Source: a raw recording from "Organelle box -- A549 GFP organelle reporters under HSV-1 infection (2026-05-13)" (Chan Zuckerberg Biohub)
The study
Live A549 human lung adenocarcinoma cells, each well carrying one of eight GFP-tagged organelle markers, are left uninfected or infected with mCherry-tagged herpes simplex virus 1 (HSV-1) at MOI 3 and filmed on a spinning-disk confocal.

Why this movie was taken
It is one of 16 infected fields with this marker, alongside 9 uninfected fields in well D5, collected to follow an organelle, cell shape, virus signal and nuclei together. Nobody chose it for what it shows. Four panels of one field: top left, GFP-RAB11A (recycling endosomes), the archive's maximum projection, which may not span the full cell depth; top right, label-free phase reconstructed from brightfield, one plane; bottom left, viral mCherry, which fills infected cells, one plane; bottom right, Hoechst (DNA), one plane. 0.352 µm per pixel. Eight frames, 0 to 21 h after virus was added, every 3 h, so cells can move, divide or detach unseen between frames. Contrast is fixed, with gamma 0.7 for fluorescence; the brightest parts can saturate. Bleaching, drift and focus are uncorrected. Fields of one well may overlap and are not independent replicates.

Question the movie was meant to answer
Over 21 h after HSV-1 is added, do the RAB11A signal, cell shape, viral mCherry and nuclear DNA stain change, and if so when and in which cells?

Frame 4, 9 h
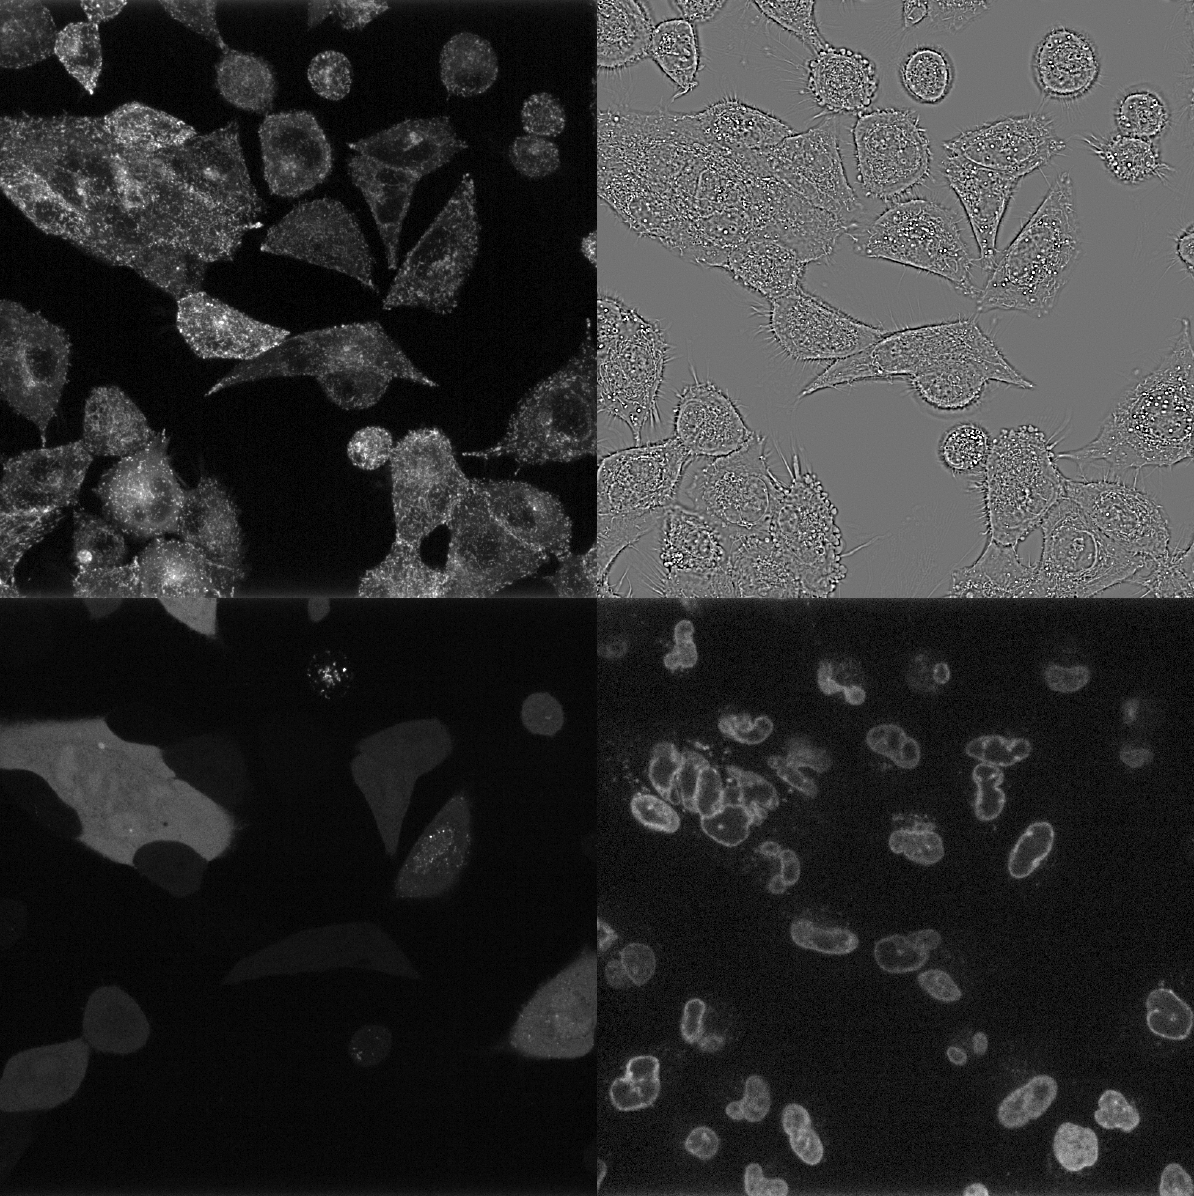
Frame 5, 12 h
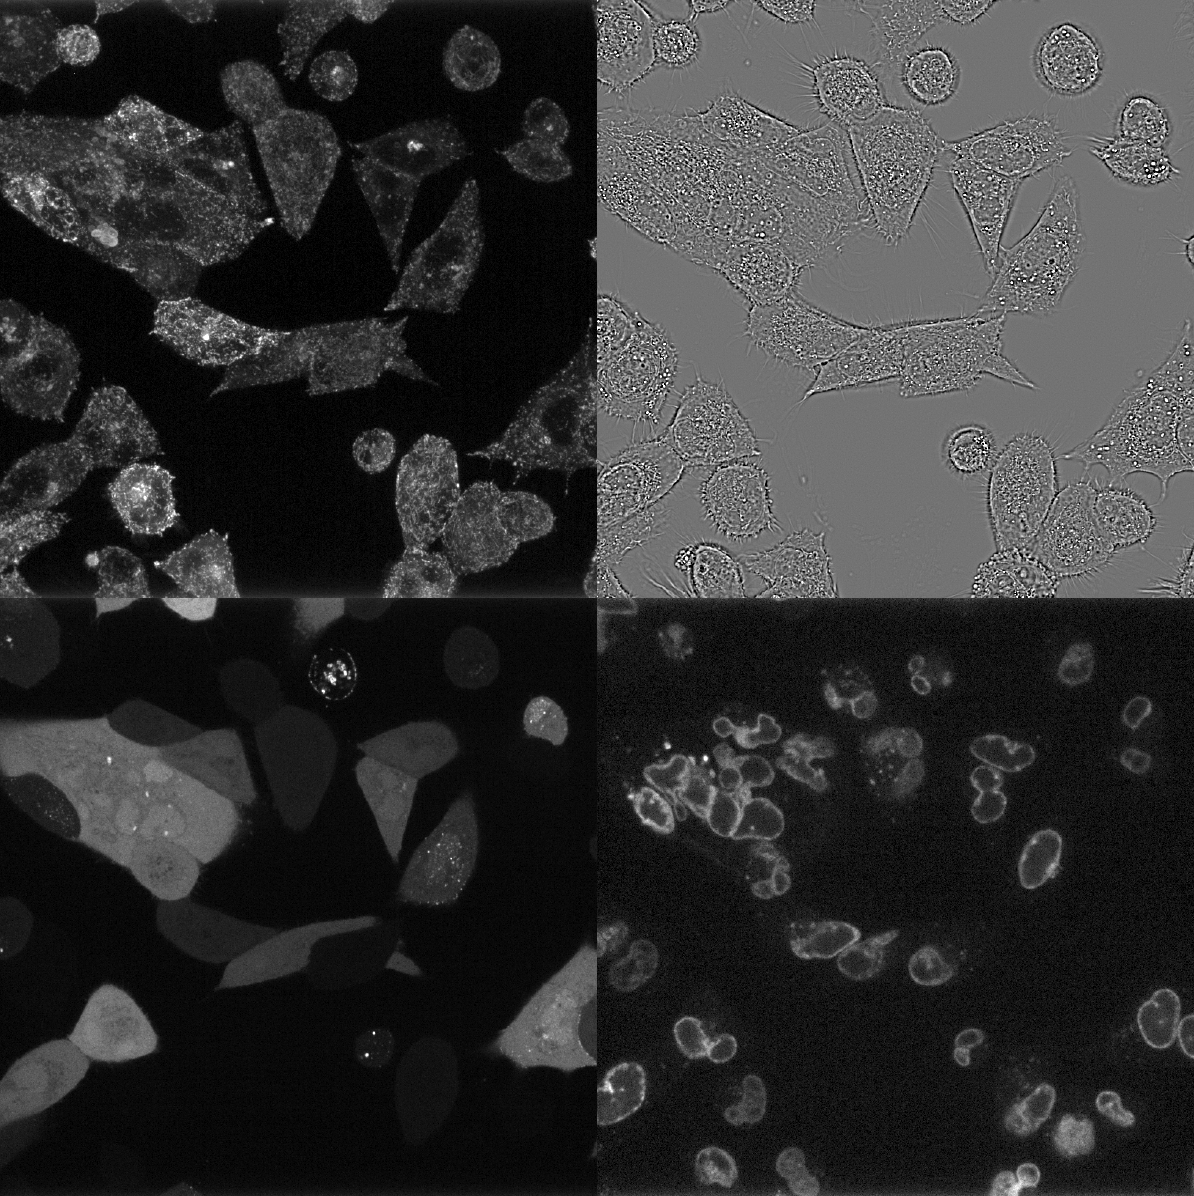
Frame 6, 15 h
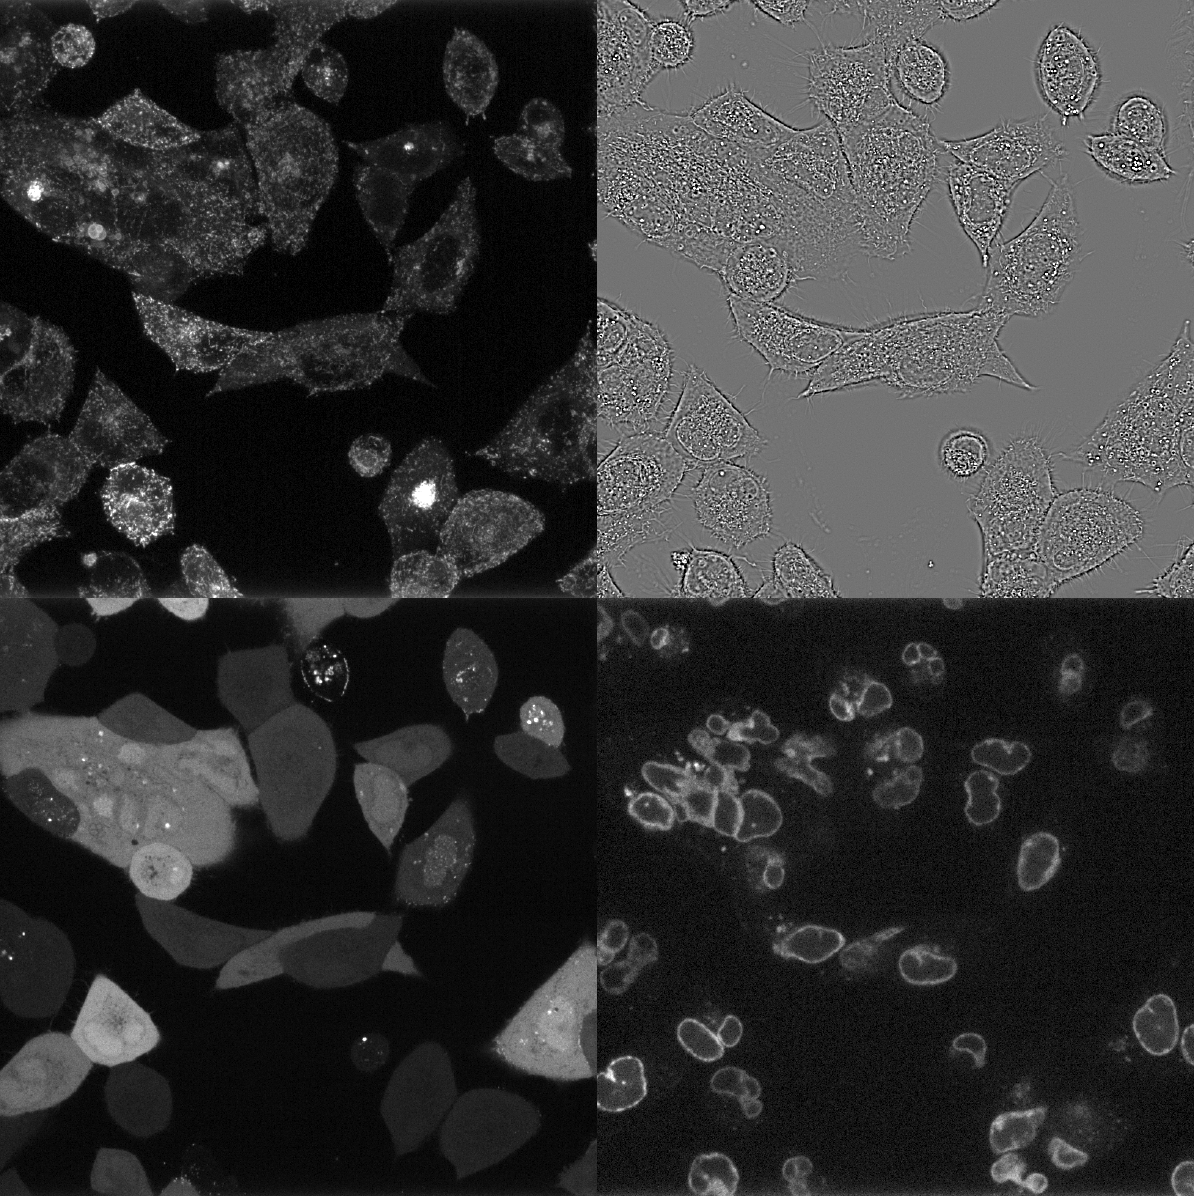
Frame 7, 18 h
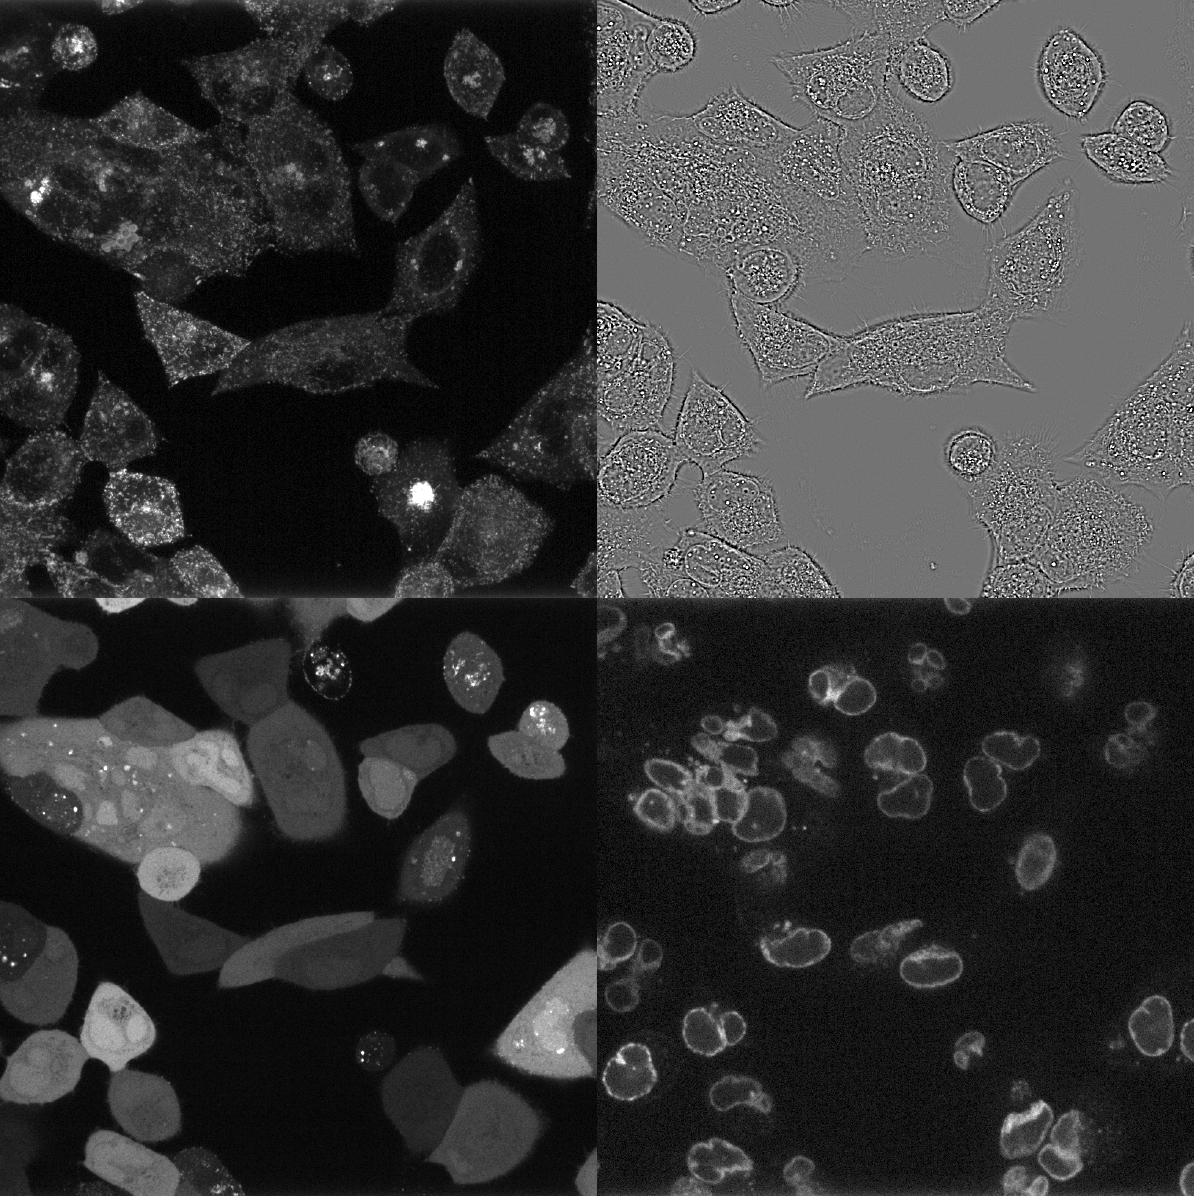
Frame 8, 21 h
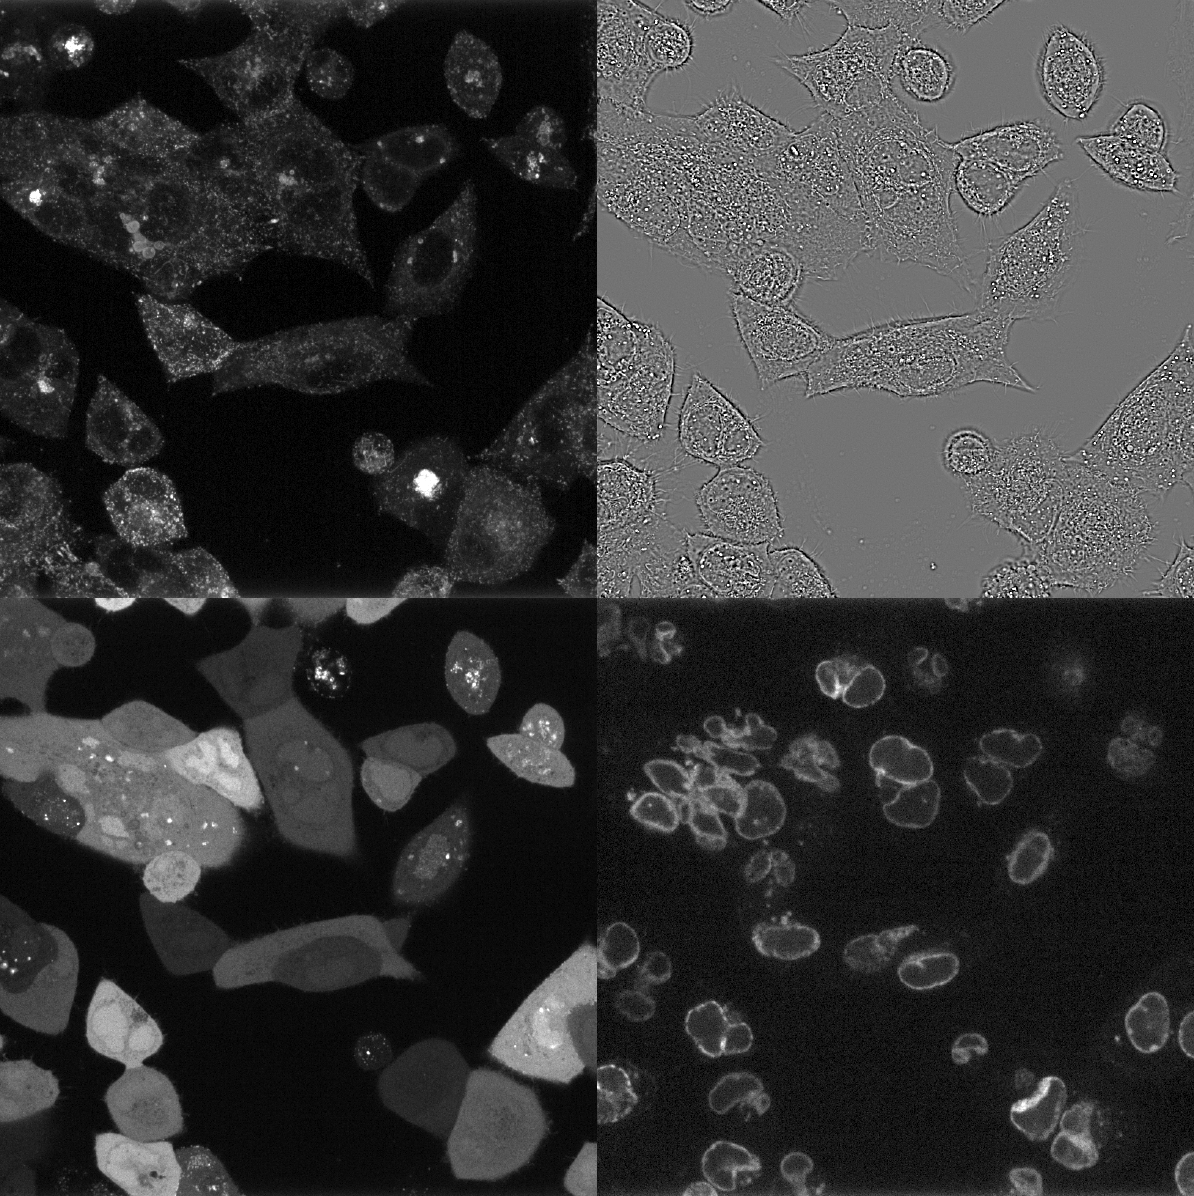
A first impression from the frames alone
The brightest RAB11A mass sits against an unusually DNA-bright, crescent-like nuclear edge. From 15 h this cell gathers RAB11A into one intense, apparently saturated body and holds it to 21 h. At nearly the same place in the DNA panel, a bright Hoechst bar or crescent stands out at 15-21 h while most nuclei show only thin rims. Membrane may be pressing on the nucleus. Alternatively, chromatin may be squeezed between two replication compartments, or one cell may be entering a condensed, dying state. Adjacency is seen in the frames; any causal link is inference. A bright nucleus already lay near this site at 3-9 h, so the DNA state may precede the mass.

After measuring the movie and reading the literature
Compact endosome mass faces a thick chromatin crescent
In one herpes-infected cell, recycling-endosome marker gathered into a compact ball beside the nucleus, and the nuclear edge facing it (seen from above) gained a thick, bright band of DNA; two cells in one other field looked similar late on, but most such balls checked lay beside nuclei without such a band.

The association is not general: of 18 hand-picked pairs of RAB11A mass and nucleus, only two have a rim more than twice as bright facing the mass as at the sides, one being this cell, and the median is about 1. Whether mass and nucleus touch in depth, and whether either causes the other, could not be tested.

Within that limit the first reader's observation holds. In the lower-right island, one cell with dim viral mCherry has dispersed RAB11A at 12 h and by 15 h a single compact, partly saturated body of about 70 um2 beside its nucleus, kept to 21 h while its other RAB11A fades. Both lie in one cell outline, and the panels are registered within about 2 px. Hoechst is low at the mass, so the DNA bar is not bleed-through.

The facing nuclear edge changes over the same frames. Its Hoechst peak is 1.4, 1.9 and 2.7 times that of the sides at 15, 18 and 21 h; other centre choices give 1.9-2.1 at 21 h. The band is 2-3 um wide, the edge goes from flat to concave, and its bearing, 39 degrees off the mass at 15 h, is within 12 degrees later. An automatic test did not rank the facing direction as extreme, though its outlines were poor. The bright nucleus at 3-9 h is only among the brighter ones, without a crescent. Chromatin was uneven at 12 h before any mass; which came first is unknown.

Two cells in field_C_5_9, picked by eye, show the pattern at 18-21 h, less steadily. Thick chromatin also lies far from any mass, and enrichment near masses varies between fields. The uninfected fields showed no such pair by eye at 21 h, but their nuclei lack rims, so they do not test the link.

The likeliest explanation, which is inference, is that known late changes coincide: host chromatin is pushed to the rim (abstracts), endosomal membranes gather beside the nucleus and late nuclei become indented. GFP is a maximum projection and Hoechst one plane, so an oblique slice through a dented rim could make the bar look thick. Chance placement remains possible. Cell death is unlikely: the cell stays spread and mCherry does not fall.

The more novel reading is active polarity, as in HCMV, where the assembly compartment draws host DNA towards itself. I found no HSV-1 report of chromatin facing a RAB11A body. HSV-1's reported loss of its microtubule-organising centre, its dispersed epithelial assembly sites and the count above all weigh against it.

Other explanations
1) Chance placement of a crescent made by uneven replication-compartment growth (about 28%). For: bars occur far from any mass (main (91,241), 158 px; main (544,483), 60 px); chromatin was uneven at 12 h before the mass; automatic sector test mixed with many negative values; successive frames of one nucleus are not independent, and no chance level was computed. Against: bearings agree within 12 degrees at 18-21 h; two similar, selected cells in field_C_5_9. 2) Active polarisation of host chromatin towards a microtubule-linked body, as described for HCMV (about 10%). For: asymmetry grows while the mass persists. Against: 2 of 18; no markers; HSV-1 is reported to lose its microtubule-organising centre. 3) Dying or condensing cell (about 4%). Against: cell stays spread, mCherry does not fall, nuclear area does not shrink (1509 px at 12 h, about 2255-2571 later, approximate). 4) Bleed-through, misregistration or another cell (about 1%): Hoechst at the mass is only about 80-100 units, one outline, registered panels. Projection and slice: GFP is a maximum projection and Hoechst one plane, so the mass could lie above or below the DNA plane; lateral adjacency is real but contact is not shown, and an oblique slice could make or exaggerate the bar. This is part of the best explanation and is not excluded. The mass could also be a GFP aggregate or lysosome; not testable.

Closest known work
Nearest opened: PMC7948757 (passages): HSV-1 reporter virus in HFF cells; early endosomes and Rab4a gather at a juxtanuclear assembly area, late nuclei often have indentations, MTOC lost. Same: juxtanuclear endosomal gathering and nuclear indentation. Left as new: only that in a few cells the thick chromatin lies on the side facing a RAB11A body; the passages read do not mention RAB11A or this. PMC8546703 (opened; commentary on Procter 2018 and 2020): HCMV assembly compartment polarises the nucleus and draws inactive histones and host DNA towards it. Similar geometry; different virus, mechanism tested. The 2020 paper, PMC7644666, was not available. PMC3447744 (passages): HCMV kidney-shaped nucleus around the assembly compartment. PMC11265375 (passages): HSV-1 centrosomal assembly compartment in neuronal cells, dispersed sites in epithelial cells. PMC9262197 (passages): HSV-1 juxtanuclear vesicles increase. PMC6832731 (passages) and PMC5378911, PMC5473834, PMC8673650 (abstracts only): HSV-1 chromatin marginalisation; no link to a cytoplasmic body in what was read. PMC8262985 (passage): Rab11 important for HSV-1 envelopment. PMC13757682 (keyword passages): review; nothing on polarity found.

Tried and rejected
Automatic segmentation plus facing-sector test, 4 infected movies, 12-21 h: mixed signs, target not extreme; not decisive because outlines include cytoplasmic Hoechst and merged nuclei, and its final summary line was cut from the output. Manual rays on 18 pairs: 2 strong, median about 1; the method does recover the visible target. Pixel enrichment, share of thick vs ordinary chromatin near a mass in main, C5_9, C5_10, C5_4: 15 h 0.06/0.08, 0.06/0.11, 0.14/0.09, 0.39/0.12; 18 h 0.21/0.08, 0.07/0.11, 0/0.02, 0.30/0.14; 21 h 0.38/0.06, 0.18/0.12, 0/0.02, 0.28/0.11. Inconsistent between fields and driven by a few cells and debris, so not counted as a general rule. Absolute-threshold counts of bright RAB11A regions were rejected: they also count ordinary cytoplasm at 0 h and in controls. Earlier rows (0-12 h) of the mass search in a check picked up other structures and are not used for the mass.

